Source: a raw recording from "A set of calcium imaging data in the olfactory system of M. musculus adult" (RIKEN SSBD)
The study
Two-photon GCaMP imaging in living adult mice of olfactory sensory neurons and of mitral/tufted cell dendrites in olfactory bulb glomeruli, under controlled nasal airflow and odor presentation. Series vary airflow rate, odor, dilution, and periodic versus continuous airflow.

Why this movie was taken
It is one trial of many, here with acetophenone 1:100 and continuous airflow in place of sniff pulses (inferred from file labels; the odor itself may be pulsed). The cells are taken to be mitral/tufted cells, dendrites in glomeruli (inferred); the GCaMP variant is not recorded. Both panels show the same 509 x 24 µm strip. Top, gray: fluorescence. Bottom: dF/F against the mean of 47-52 s, blurred by 4 µm; black no change, red +30%, yellow +80%, white +150% or more (clipped), blue -25%, cyan -50%. There are 207 frames, 0.106 s apart, each the mean of 3 scans, covering 47.0 to 68.8 s of a 76 s recording. Stimulus times are not recorded; odor onset is estimated at about 54 s from other trials in the series, and no offset is given. There is no motion or bleaching correction, so shifts of the tissue can also change dF/F.

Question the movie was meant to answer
Does fluorescence in this strip change around odor presentation under continuous airflow, and if so where, when, in which direction and for how long?

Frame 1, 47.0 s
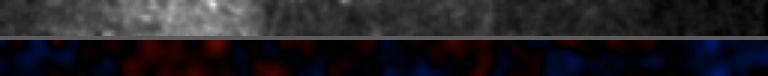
The strip crosses the glomerular layer of the olfactory bulb, where sensory axons carrying one receptor type converge on a glomerulus and release glutamate onto the apical tufts of mitral and tufted cells, taken here to be the GCaMP-expressing cells. Depolarisation and synaptic input let calcium into these dendrites, and GCaMP brightens as it binds that calcium. Periglomerular and short-axon cells can inhibit the tufts and sensory terminals, so an odor may raise calcium in some glomeruli and lower it in others. In other work, nasal airflow itself can drive mechanosensitive sensory neurons, and sniffing normally packages input into bursts; steady airflow removes that rhythm, so this trial asks what acetophenone evokes without it.

At 47.0 s, before the estimated odor onset, the dendrites appear to be at rest under ongoing input. One stretch of neuropil roughly 110 µm wide is brightest, about the size of a glomerulus, but its resting brightness could reflect denser tufts, more indicator or better focus as much as higher calcium. The dF/F map shows only weak, patchy deviations: slightly positive over much of that bright neuropil, slightly negative at the dim far end. Those are probably spontaneous fluctuation, photon noise or small tissue shifts; one frame cannot separate them, and no glomerulus shows a strong coherent response.

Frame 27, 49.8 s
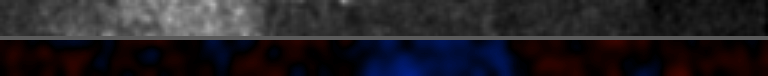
The glomeruli stay at baseline, with weak fluctuations that rise and fall within about half a second and no sustained response, as expected before the estimated odor onset. Some of these fluctuations are shared across a glomerulus-sized patch of dendrites. Much of the bright neuropil dips slightly at 47.4 s, rises together at 48.4 s, most clearly over about 65 µm, and is near baseline again by 48.8 s. A neighbouring stretch about 100 µm wide is dimmer at 49.8 s, while the tissue on either side is not.

Photon noise alone would be unlikely to line up over such distances. Spontaneous input shared by tufts of one glomerulus, coupled through glutamate spillover and gap junctions as known from other work, could do it. Slight focus shifts could too, especially where brightness changes abruptly. The dim far end flips sign repeatedly, so its earlier negative value was not lasting suppression. Any odor effect must be larger or longer than this flicker.

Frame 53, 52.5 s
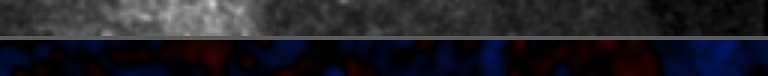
The dendrites are still in their pre-odor state, and one stretch about 100 µm wide, next to the brightest neuropil, now looks like a unit with its own ongoing activity. It is low at 49.8 s, rises by 50.2 s, slips back at 50.5 s, is up again at 51.0 s, drops at 51.6 s and rises twice more, at 51.8 and 52.1 s, each time by less than 10% on average, before returning near baseline at 52.5 s. Its two halves move together and much the same borders return with either sign, so this is probably a single glomerulus, whose tufts share spontaneous sensory input and local excitation.

The brightest neuropil does not follow it. It dips at 50.7 s and rises at 51.6 s, opposite to its neighbour, although at 51.0 s both are slightly up, so any opposition is loose. That argues against a brightness change common to the whole strip. The fine texture of the neuropil stays in place to within about 0.2 µm, which makes sideways movement an unlikely cause, though a change in depth is harder to exclude. Nothing is sustained, so the 52.1 s rise is not evidence of an odor response.

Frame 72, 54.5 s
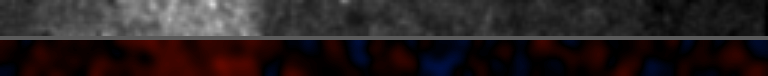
The glomeruli still show only brief, weak fluctuations, and no odor response can yet be distinguished even though the estimated onset near 54 s has passed. A stretch of dendrites about 90 µm wide toward the dim end, well separated from the brightest neuropil, dips at 52.8 s, rises at 53.9 s and is mostly back near baseline by 54.2 s. Its repeated borders fit tufts sharing input within one glomerulus, but at 53.9 s part of the dim far end rises with it, so that rise is not confined to one unit.

The brightest neuropil then dips at 54.2 s and is weakly raised by 54.5 s, by about 6% on average. This could be the start of sensory input, but one frame cannot show that, and flicker of this size has come and gone several times already. Reversals within about 0.3 s do not rule out calcium: fast GCaMP variants can lose half their signal in roughly 0.14-0.28 s in other neurons (PMC10060165), and the tissue texture hardly shifts. A real odor response should be larger or should persist.

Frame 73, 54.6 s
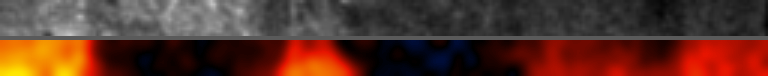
Several glomeruli switch on together within about 0.1 s, the first change well above the earlier flicker and probably the start of the acetophenone response. The strongest rise, about 60%, fills dendrites at the strip's bright end; a separate patch about 50 µm wide beyond the brightest neuropil rises about 35%, more along one edge, the dim far end rises about 25%, and the 90 µm unit beside it has begun to climb, by about 15%. Sensory axons probably release glutamate onto these tufts almost simultaneously, and the depolarised mitral/tufted dendrites admit calcium.

The brightest neuropil, lying between the two strongest patches, returns to about baseline, so its weak rise at 54.5 s was probably flicker rather than early sensory input. Sharp borders against this quiet neighbour fit receptor-specific input to individual glomeruli and argue against a uniform brightness change. A sudden tissue shift could still contribute, so persistence will be the test. The faint decrease in another stretch is within earlier flicker and does not establish inhibition.

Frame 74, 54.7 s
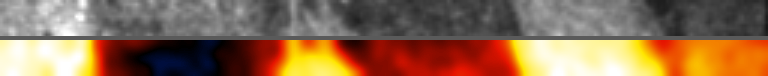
The odor response, still probably acetophenone, is now growing steeply and spreading, with each glomerulus following its own time course. The fastest rise is in the roughly 95 µm patch toward the dim end that fluctuated as a unit earlier: its tufts go from about 15% to 130-140% within 0.1 s, catching up with the bright end and overtaking the other early responders. Strong, nearly synchronous sensory glutamate, probably amplified by tufted-cell excitation within the glomerulus, could drive calcium entry this fast. The bright end reaches about 140%, near the display ceiling, the 50 µm patch about 80%, and the far end about 50-60%.

The stretch that was faintly negative at 54.6 s is now up about 20%, so that decrease was not sustained inhibition; its weak rise could be its own input or out-of-focus light from its neighbours. The brightest neuropil stays near baseline and keeps its texture, which argues against gross tissue movement. Its faint central dip is within flicker, so it may simply lack effective input or be held down by inhibition.

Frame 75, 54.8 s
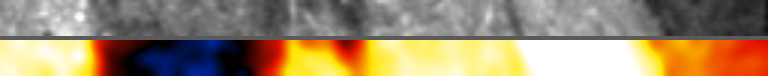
A further glomerulus now joins the response about 0.2 s after the first ones. Tufts across the roughly 105 µm stretch between the 50 µm patch and the strongest glomerulus jump from about 20% to about 120% within 0.1 s. Brightening this uniform, with its own borders and visible in the raw fluorescence, means light scattered from neighbours cannot be the main cause, as I allowed at 54.7 s. Its sensory neurons were probably recruited slightly later, or its mitral/tufted cells needed more input before recurrent excitation drove them.

The strongest glomerulus now exceeds the 150% display ceiling almost throughout, so its peak can't be read. The bright end, the 50 µm patch and the far end have stopped climbing or slipped back, so rises are staggered across glomeruli.

The brightest resting neuropil still does not join, and its central dip broadens to about 5-10%. Lateral inhibition through periglomerular or short-axon cells could do this, but the dip must last to exceed flicker.

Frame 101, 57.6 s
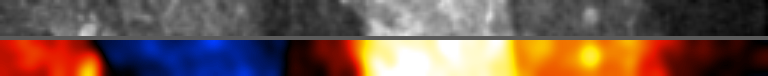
The acetophenone response becomes a regular train of bursts, and each glomerulus follows it differently. Tufts at the bright end burst five times, about 0.6 s apart, rising to about 140% or more and falling to 30-45% between bursts, and the formerly strongest glomerulus cycles with them down to about 50-60%. The drive is therefore rhythmic despite continuous airflow, most simply because the odor itself arrives in pulses, although breathing could also gate it; mitral and tufted cells can follow odor pulsed at 2 Hz (PMC9145232). Bursts in the 50 µm patch shrink from nearly 100% to under 60%, and the far end fades from about 55% to near baseline over some 3 s, probably as their sensory input or synapses adapt.

The late-joining glomerulus exceeds the display ceiling from 54.9 s, and raw fluorescence puts its first peak near 200%, so it is now the strongest. It falls only to about 90% between the early bursts, and later troughs are shallower, so its calcium accumulates.

The brightest resting neuropil is now convincingly suppressed, to about -20 to -25%, with its texture in place. It eases after each burst and is deepest about 0.15-0.2 s after the bright end's next peak, as expected if the bursts recruit lateral inhibition; odor could also suppress its own sensory neurons.

One round, roughly 10 µm structure outlasts its tufts in the troughs; it may be a juxtaglomerular cell body clearing calcium slowly.

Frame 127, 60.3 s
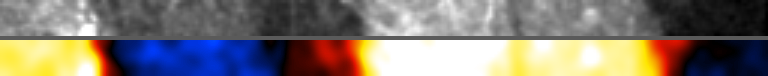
The glomeruli are still under pulsed odor drive about 6 s after the response began. The bright end fires five more bursts, making ten in all, so evenly spaced at about 0.61 s that an external pulse train is the likeliest pacemaker, though steady breathing remains possible. Each burst rises steeply and falls more slowly, as GCaMP should follow brief calcium entry. The same order holds in each cycle: the bright end and the 50 µm patch lead, the formerly strongest glomerulus follows by about 0.06 s and the late-joining one by about 0.17 s, so a shared input is delayed differently by sensory neuron type or local circuitry.

Responses to later bursts diverge. Tufts at the bright end keep reaching about 140%, those of the formerly strongest glomerulus decline a little, and the 50 µm patch fades to about 20%. The late-joining glomerulus no longer falls below about 125%, so its calcium outlasts the gaps between bursts.

The suppressed neuropil also cycles, reaching about -20% some 0.15 s after each bright-end peak and easing to between -7% and baseline before the next. This timing favours lateral inhibition recruited by the bursts. Its mean depth is shrinking, perhaps because the inhibition adapts. The round structure matches its tufts at the peaks but stays well above them in every trough, which supports slow calcium clearance in a cell body.

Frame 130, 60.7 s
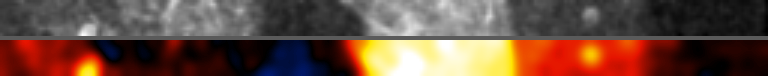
The tufts enter another trough of the odor-driven cycle, and the suppressed glomerulus is released as its neighbours fall silent. Tufts at the bright end drop from about 110% to 20% in about 0.3 s, and those of the formerly strongest glomerulus from about 130% to 35%, at the same pace as after earlier bursts but slightly further. The brightest resting neuropil is still near -18% at 60.45 s, after that fall has begun, then climbs to baseline or just above by 60.7 s, with its fine texture still in place. This opposite, slightly delayed recovery fits lateral inhibition fading so that ongoing sensory input can restore dendritic calcium, as it did in part between earlier bursts.

The late-joining glomerulus only sags slightly, to about 130%, so its activity bridges this trough too. Because it remains high while the suppression lifts, it is unlikely by itself to be the source of that inhibition; the cycling glomeruli are better candidates. Part of the 50 µm patch slips slightly below baseline, but only briefly so far. On the established rhythm, the next burst is only just due.

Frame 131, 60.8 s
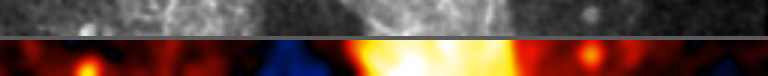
The next burst fails to arrive, so the effective odor drive to the cycling tufts has probably ended. After ten evenly spaced bursts, the bright end should by now be rising again; instead it falls from about 20% to under 10%, and the formerly strongest glomerulus from about 35% to about 20%, both below every earlier trough. Sensory glutamate release has probably stopped while the dendrites clear calcium. The fall continues the decline of the last burst at much the same pace, so no extra inhibition or focus shift is needed to explain it.

The late-joining glomerulus stays near 130%, still active without a fresh burst. The brightest resting neuropil stays released, with patches up 10-15%, too weak to call rebound. The edge of the 50 µm patch next to it is about 5-10% below baseline, so its excitation may be giving way to inhibition, though the change is small.

Two round, cell-sized structures, one near the bright end, keep about 50-60% while the tufts around them are near 10-15%. This fits slow clearance in juxtaglomerular cell bodies, although separate input is possible.

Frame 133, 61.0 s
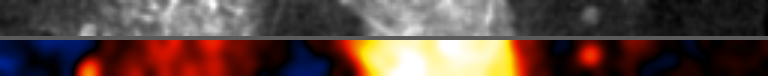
The previously suppressed glomerulus now overshoots its resting level while the tufts on one side of it slip just below theirs. Across the brightest resting neuropil, mean dF/F climbs over successive frames from about 10% to 20%. I called that rise too weak for rebound at 60.8 s, but it is now well above the pre-odor flicker of under 10% and looks like an early rebound, probably as lateral inhibition lifts and ongoing sensory input meets rested terminals and dendrites. It must last to be secure.

Tufts at the bright end drop from just under 10% to about 5% below baseline, perhaps because inhibition outlasts their lost input or the released glomerulus now inhibits them; so small a change could still be flicker. The formerly strongest glomerulus settles near baseline.

Both round structures dim steadily, to about 30-40%, but stay above their tufts, which supports slow calcium clearance in cell bodies. The late-joining glomerulus holds at about 135%. With no burst reaching the cycling glomeruli, this high neighbour is not enough to keep the released glomerulus suppressed.

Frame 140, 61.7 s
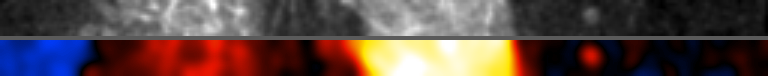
The tufts at the bright end pass from a lost response into clear suppression. Their dF/F sinks steadily from about -5% to -18%, almost uniformly up to the border with the neighbouring glomerulus. The persistence and depth exceed earlier flicker, so resting calcium entry has probably been cut, by inhibition outlasting the odor drive, by after-hyperpolarisation or by loss of ongoing sensory input; a slow focus shift is less likely with the neighbouring texture steady.

The brightest resting neuropil holds an overshoot of about 20-25%, which now favours rebound over flicker. The 50 µm patch is slightly above baseline by 61.4 s, so the shift to inhibition I suggested at 60.8 s did not last there. Two bursts have now been missed on the 0.6 s rhythm, strengthening the case that odor drive has ended here, yet the late-joining glomerulus stays above 130% and no longer pulses. Its plateau therefore outlasts the pulsed input that built it, perhaps through slow sensory decay or local excitation.

The round structure near the bright end drops from about 40% to near baseline, the other only to about 20%. Clearance may differ between them, though the first lies at the strip's edge, where movement could hide it.

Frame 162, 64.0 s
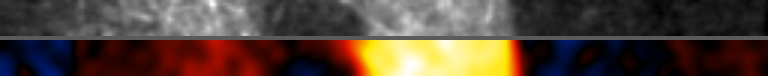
Most glomeruli are now drifting back toward rest, while the late-joining one stays strongly active. Tufts at the bright end hold their suppression at about -18 to -20% until about 62.3 s, then recover through -15% at 62.8 s to about -5% by 64.0 s. That 2-3 s dip probably reflects outlasting inhibition or after-hyperpolarisation wearing off, or ongoing sensory input returning. The neighbouring brightest neuropil fades only modestly, to about 10-20%, so its release alone is unlikely to have caused the suppression, as I suggested at 61.0 s.

No new burst appears more than 3 s after the last, when five more would have been due on the earlier rhythm, supporting the end of effective odor drive to the cycling glomeruli. The late-joining glomerulus slips only a little and stays above 100%, far slower than its own falls between early bursts. Slow indicator decay therefore cannot explain it; continuing sensory input or persistent local excitation is more likely.

The remaining round structure fades smoothly from about 20% to near baseline, fitting slow calcium clearance from a cell body.

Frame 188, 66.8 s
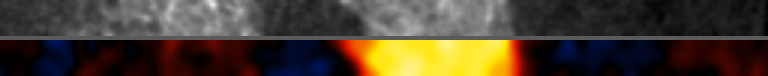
The late-joining glomerulus is now the only one still strongly excited, about 12 s after the response began, while the rest of the strip settles close to rest. Its dendrites slip only slowly, to about 95-105%, with fine texture and borders unchanged. Calcium entry therefore nearly matches clearance, probably because high-affinity sensory axons still respond to lingering odor, or because local excitation sustains itself; without the offset time, the frames cannot tell these apart.

The suppressed-then-released glomerulus loses its overshoot unevenly: one narrow strand still touches 30% at 64.5 s, then most of the neuropil fades to about 10% or less, as expected for a rebound wearing off. The bright end keeps recovering, from about -5% to baseline, so its suppression has essentially ended.

The 50 µm patch drifts from slightly above rest to about 3-5% below it. That is no larger than flicker, and the patch was not depressed when its active neighbour was brighter, so inhibition from that neighbour is only one possibility. The formerly strongest glomerulus only fluctuates.

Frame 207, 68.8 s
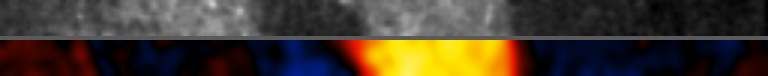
The late-joining glomerulus remains the only strongly excited one at the end of the movie, about 14 s after the response began. Its tufts hold at about 80-100%, wavering slowly: they dip below 80% at 68.2 s, regain about 100% by 68.5 s and are back near 80% at 68.8 s. Such a recovery needs renewed calcium entry, so lingering sensory drive or local excitation still fits better than slow indicator decay. The 0.6 s rhythm has not returned. The movie ends before this response does.

The 50 µm patch stays about 5% below baseline, at most about 10% in places. The shift lasts too long for flicker but is small. Weak lateral inhibition from its active neighbour could cause it, yet that neighbour is fading while the shift is if anything deepening. Fading scattered light from the neighbour, slight bleaching or focus drift would fit as well.

The brightest resting neuropil loses the last of its overshoot by 68.8 s. The bright end is about 5% above baseline, so its suppression has ended, and the formerly strongest glomerulus only flickers.

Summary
Sensory axons carrying one receptor type excite the mitral/tufted tufts of one glomerulus, local inhibitory cells link neighbouring glomeruli, and GCaMP reports the resulting dendritic calcium. From 47.0 to 54.5 s the tufts showed only weak, brief fluctuations, shared within glomeruli. At 54.6 s several glomeruli brightened almost together, probably responding to acetophenone, and a further one joined about 0.2 s later. The response was a train of ten evenly spaced bursts, about 0.61 s apart, ending with the burst that peaked near 60.3 s. The bright end burst undiminished, the formerly strongest glomerulus declined slightly, the 50 µm patch faded from nearly 100% to about 20%, and the far end faded over about 3 s. The late-joining glomerulus peaked highest, and its bursts merged into a plateau. The brightest resting neuropil instead fell to about -20 to -25%, deepest just after each burst and easing between bursts, probably through lateral inhibition. When the eleventh burst failed to come, this neuropil overshot by 20-25%, fading over several seconds, and the bright end dipped to about -18 to -20% for 2-3 s. At 68.8 s the late-joining glomerulus still held about 80%.

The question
Largely answered. Fluorescence clearly changes near the estimated odor onset, and each glomerulus has its own direction and duration: a fading response of about 3 s at the far end, ten bursts over about 6 s at the bright end and in the formerly strongest glomerulus, the same ten but shrinking in the 50 µm patch, at least 14 s in the late-joining one, and a pulsed decrease of about 6 s followed by overshoot in the brightest resting neuropil. The onset at 54.6 s, the regular rhythm, the missing burst at 60.8 s and the persistence at 68.8 s show this. Assigning these changes to acetophenone remains an inference without stimulus times or a blank trial. Clipping hides some peaks, and the longest response outlasts the movie. Sideways tissue movement stayed within about 0.2 µm, so it does not explain the changes, although small depth shifts could affect the weakest ones.

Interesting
First, glomeruli burst at about 1.65 Hz despite continuous airflow, always in the same order, the formerly strongest about 0.06 s and the late-joining one about 0.17 s behind the bright end. So regular a train most simply means the odor was pulsed, and mitral/tufted cells can follow pulsed odor (PMC9145232); breathing is the main alternative. I am confident of the rhythm and order, not of the pacemaker. Valve timing and respiration records, or an unpulsed odor trial, would settle it.

Second, one glomerulus was suppressed burst by burst while its neighbours cycled, then overshot when they fell silent. The late-joining glomerulus stayed high throughout that overshoot, so its activity alone is not enough to suppress. Lateral inhibition from cycling glomeruli with rebound is likely (moderate confidence); odor suppression of that glomerulus's own sensory neurons is an alternative. Imaging its sensory terminals, and locally blocking GABA receptors or silencing short-axon cells, would separate them.

Third, one glomerulus turned pulsed input into a plateau that outlasted the pulses by more than 8 s. Early on, its signal fell substantially between bursts, so slow indicator decay is not the reason. High-affinity sensory input from lingering odor or self-sustaining local excitation could explain it; I am confident of the persistence, less so of the mechanism. A dilution series and imaging of sensory terminals alongside tufts would help.

